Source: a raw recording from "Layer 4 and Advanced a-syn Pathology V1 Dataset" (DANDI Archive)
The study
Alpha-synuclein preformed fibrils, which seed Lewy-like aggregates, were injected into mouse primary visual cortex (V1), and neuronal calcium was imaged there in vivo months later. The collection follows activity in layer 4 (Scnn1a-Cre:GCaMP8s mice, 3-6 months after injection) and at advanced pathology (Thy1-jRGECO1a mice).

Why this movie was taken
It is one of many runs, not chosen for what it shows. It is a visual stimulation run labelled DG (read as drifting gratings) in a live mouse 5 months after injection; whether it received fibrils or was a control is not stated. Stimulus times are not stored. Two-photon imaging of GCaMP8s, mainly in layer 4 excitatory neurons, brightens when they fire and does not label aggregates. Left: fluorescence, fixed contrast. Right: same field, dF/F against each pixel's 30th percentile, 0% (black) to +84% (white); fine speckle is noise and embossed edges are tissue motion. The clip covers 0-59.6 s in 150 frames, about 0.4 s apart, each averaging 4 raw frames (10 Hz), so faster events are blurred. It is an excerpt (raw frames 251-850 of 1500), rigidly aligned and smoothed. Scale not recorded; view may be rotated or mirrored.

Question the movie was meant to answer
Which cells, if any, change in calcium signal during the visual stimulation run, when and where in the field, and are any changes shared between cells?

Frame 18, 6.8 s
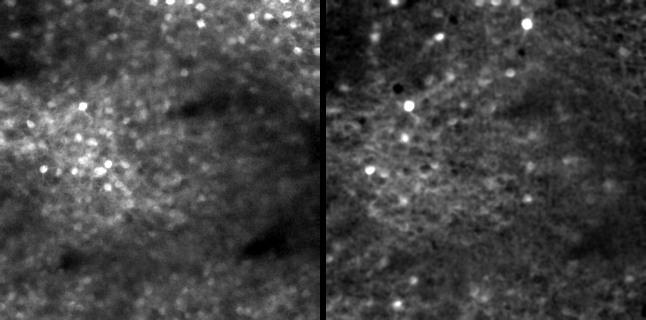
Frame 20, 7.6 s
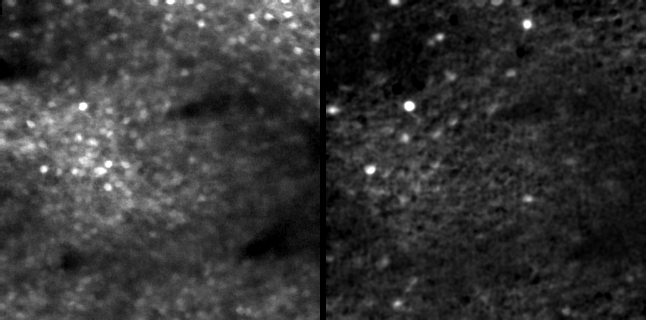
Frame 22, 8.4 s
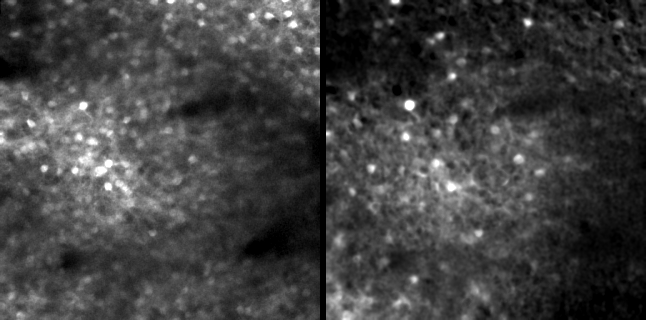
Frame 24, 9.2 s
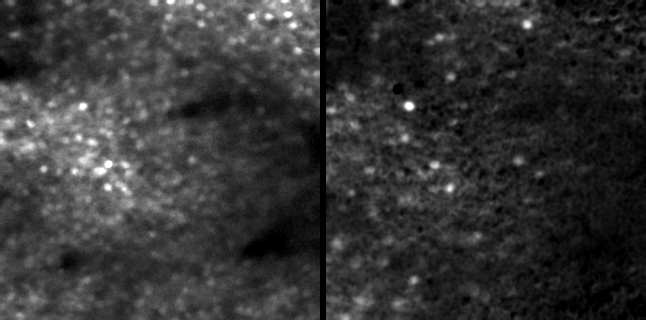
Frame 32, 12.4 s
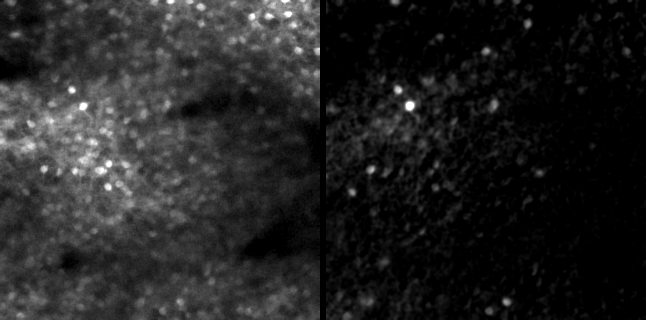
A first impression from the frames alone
Each of two adjacent neurons seems to share its active period with a different distant cell. Seen: the upper-margin neuron is strong at 6.8-12.4 s, while one distant soma close to the field edge is also above baseline (6.8, 7.6, 8.4, 9.2, and more weakly 10.0-12.4 s). Its neighbour is active with a different distant soma at 16.8-20.4, 22.0, 35.6, 37.2, 38.8 and 45.6 s. So the swap between touching cells may be a swap between two interleaved groups. Established: mouse V1 intermixes neurons of different preference, and similarly tuned cells can be far apart. Inference: shared tuning or recurrent membership of different assemblies. Coupling is incomplete: at 40.8 s the neighbour is intense without a clear partner.

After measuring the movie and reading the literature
Close neurons keep time with different distant cells
In one minute of recording, two nearby visual-cortex neurons are active at largely different times, each together with different distant cells, but 78 of 184 close pairs here fit the same description, as do many pairs in three other recordings, so it looks like ordinary mixed cortical activity.

Whether shared tuning or assembly membership links these cells cannot be tested: stimulus times, behaviour and treatment are not stored, and only 60 s are available. What can be checked is timing, and it partly bears the reader out.

The first neuron (A) is bright from 3.6 to 18 s; a cell 144 px away (P1) flares from 6 to about 13 s. The neighbour (B) switches on at 10 s and fires in six bouts. A cell 129 px away (P2a) clearly joins four, touches one and misses the first. Over the clip A-P1 correlates at 0.79 and B-P2a at 0.50 after neuropil removal, 0.67 and 0.53 after global removal, while crossed pairs are not positive.

The evidence against the wording is substantial. The neurons are separated by a gap, not touching, and both are active at 10-17.6 s, with total overlap at chance. A-P1 is one shared episode with onsets over 2 s apart; after 24 s its correlation is weak (0.24, p=0.075), and the higher value after global removal is probably a regression residual. P2a fires once without B. The second candidate for B fails after 24 s. Neither partner is unique: 20 cells follow A and 18 follow B. The two sets share no cell, but that proves little, since 441 of 445 comparable pairs also share none.

The broader idea, that close cells keep time with different distant cells, holds for 78 of 184 neighbouring pairs here, against 22-39 in surrogates. It recurs in all three movies opened: 216 of 469 in a spontaneous run of this mouse, 80 of 259 in another run of it, and 22 of 49 in one other mouse. But pairs over 100 px apart fit the description more often (56% here), so being neighbours adds nothing. This is ordinary mixed activity in the two mice sampled. Its presence in a spontaneous run means co-activity alone cannot show shared grating preference.

Four-frame averaging blurs timing below 0.4 s but cannot make second-long bouts; the excerpt could make one episode look like a partnership. Motion and scattered light fit poorly. Nothing tests a fibril effect.

No paper on this dataset was found. The nearest opened work finds co-active visual cortex ensembles with the same surrogate test (PMC8376248); another shows only weak spatial clustering of tuning in mouse V1 (PMC4974656). Only the particular cells are new. The next test is the full run aligned to grating direction.

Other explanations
1. Selection: with 137-138 distant cells, some partner is always available. B-P2a is at the 98.7th and A-P1 at the 99.4th percentile of 11,276 distant pairs; 144 pairs reach r=0.48. A neighbour pair fits the description in 22-39 of 184 surrogate cases, so roughly 40% of the observed count is expected from independent slow traces. Against chance alone: the real count is 78. For A-P1 as a repeatable pair, about 50% likely coincidence.
2. Shared slow state (arousal, running, early high activity): the field median is higher in the first 20 s and onsets cluster. Correlations survive high-pass and global removal over the whole clip, but a state affecting only some cells is untested. 20-25%.
3. Analysis artefact: removing a global signal can create shared residuals. It probably did so for A-P1 after 24 s. B-P2a stands with neuropil removal alone (0.50). Distorts sizes, about 30% likely to matter for A-P1; under 10% for B-P2a.
4. Motion or focus: somata brighten as filled discs, and A and B differ 19 px apart. No non-rigid correction was done. Under 5%.
5. Neuropil or scattered light: partners are 129-182 px away and neuropil traces do not reproduce the events. Under 3%.
6. Fibril pathology: treatment unstated, so untested; nothing here points to it. About 2%.
7. A and B suppressing each other: co-active at 10-17.6 s with chance overlap. Under 3%.

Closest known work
Nearest opened: PMC8376248 (keyword passages only): layer 2/3 visual cortex ensembles from pairwise coactivity against 1000 circular-shift surrogates, spontaneous and evoked, drawn on spatial maps. Same: co-active cells and the same type of test. Differs: layer 2/3, tracked over weeks, no fibrils.
PMC4974656 (keyword passages only): tuning in mouse V1 by two-photon imaging; reviews the salt-and-pepper view and finds weak clustering, length constant about 38 um. Same principle: diverse neighbours, and here mean correlation falls weakly with distance in three of four movies but not in the fourth. Differs: known tuning, not raw co-activity; no fibrils.
What is left as new: only the particular cells and this layer 4 preparation; no new principle.
Not opened: PMC5078743 (orientation preferences mixed horizontally with weak clustering), PMC5746254 (stronger excitation between V1 neurons with similar responses), PMC8643497 (cortical dysfunction after striatal synuclein seeding).

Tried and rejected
Crossed pairs A-B, A-P2a, B-P1 as negative controls: none positive. Shifted surrogate populations as calibration of the nominal 5% test: 1-4% significant cells in this movie, 3-5% high-passed; 2-8% and 2-10% in the others, so mildly inflated there. Split clip: A-P1 and B-P2b weaken after 24 s. Split-half partner lists: 8 of 15 of A's and 6 of 18 of B's first-half distant partners stay above 0.4 in the second half; A's may share the residual artefact. Disjoint correlate sets as proof of two groups: rejected. Adjacency as special: rejected. Cell (185,72) as partner: no correlation after global removal. Stimulus rhythm from population onsets: only a weak bump near 5 s. Field matching with flips and rotations: none.
Processing: averaging 4 raw frames blurs order below 0.4 s and can make near-coincident rises look simultaneous, but cannot produce bouts lasting seconds in one of two close cells. The per-pixel 30th-percentile baseline hid B's low periods (it shows as a dark disc early); the left-panel traces avoid it. Excerpting 600 of 1500 raw frames could make a brief episode look like a lasting partnership, especially A-P1.
Not done: full run, running or pupil regression, non-rigid correction, stimulus alignment.

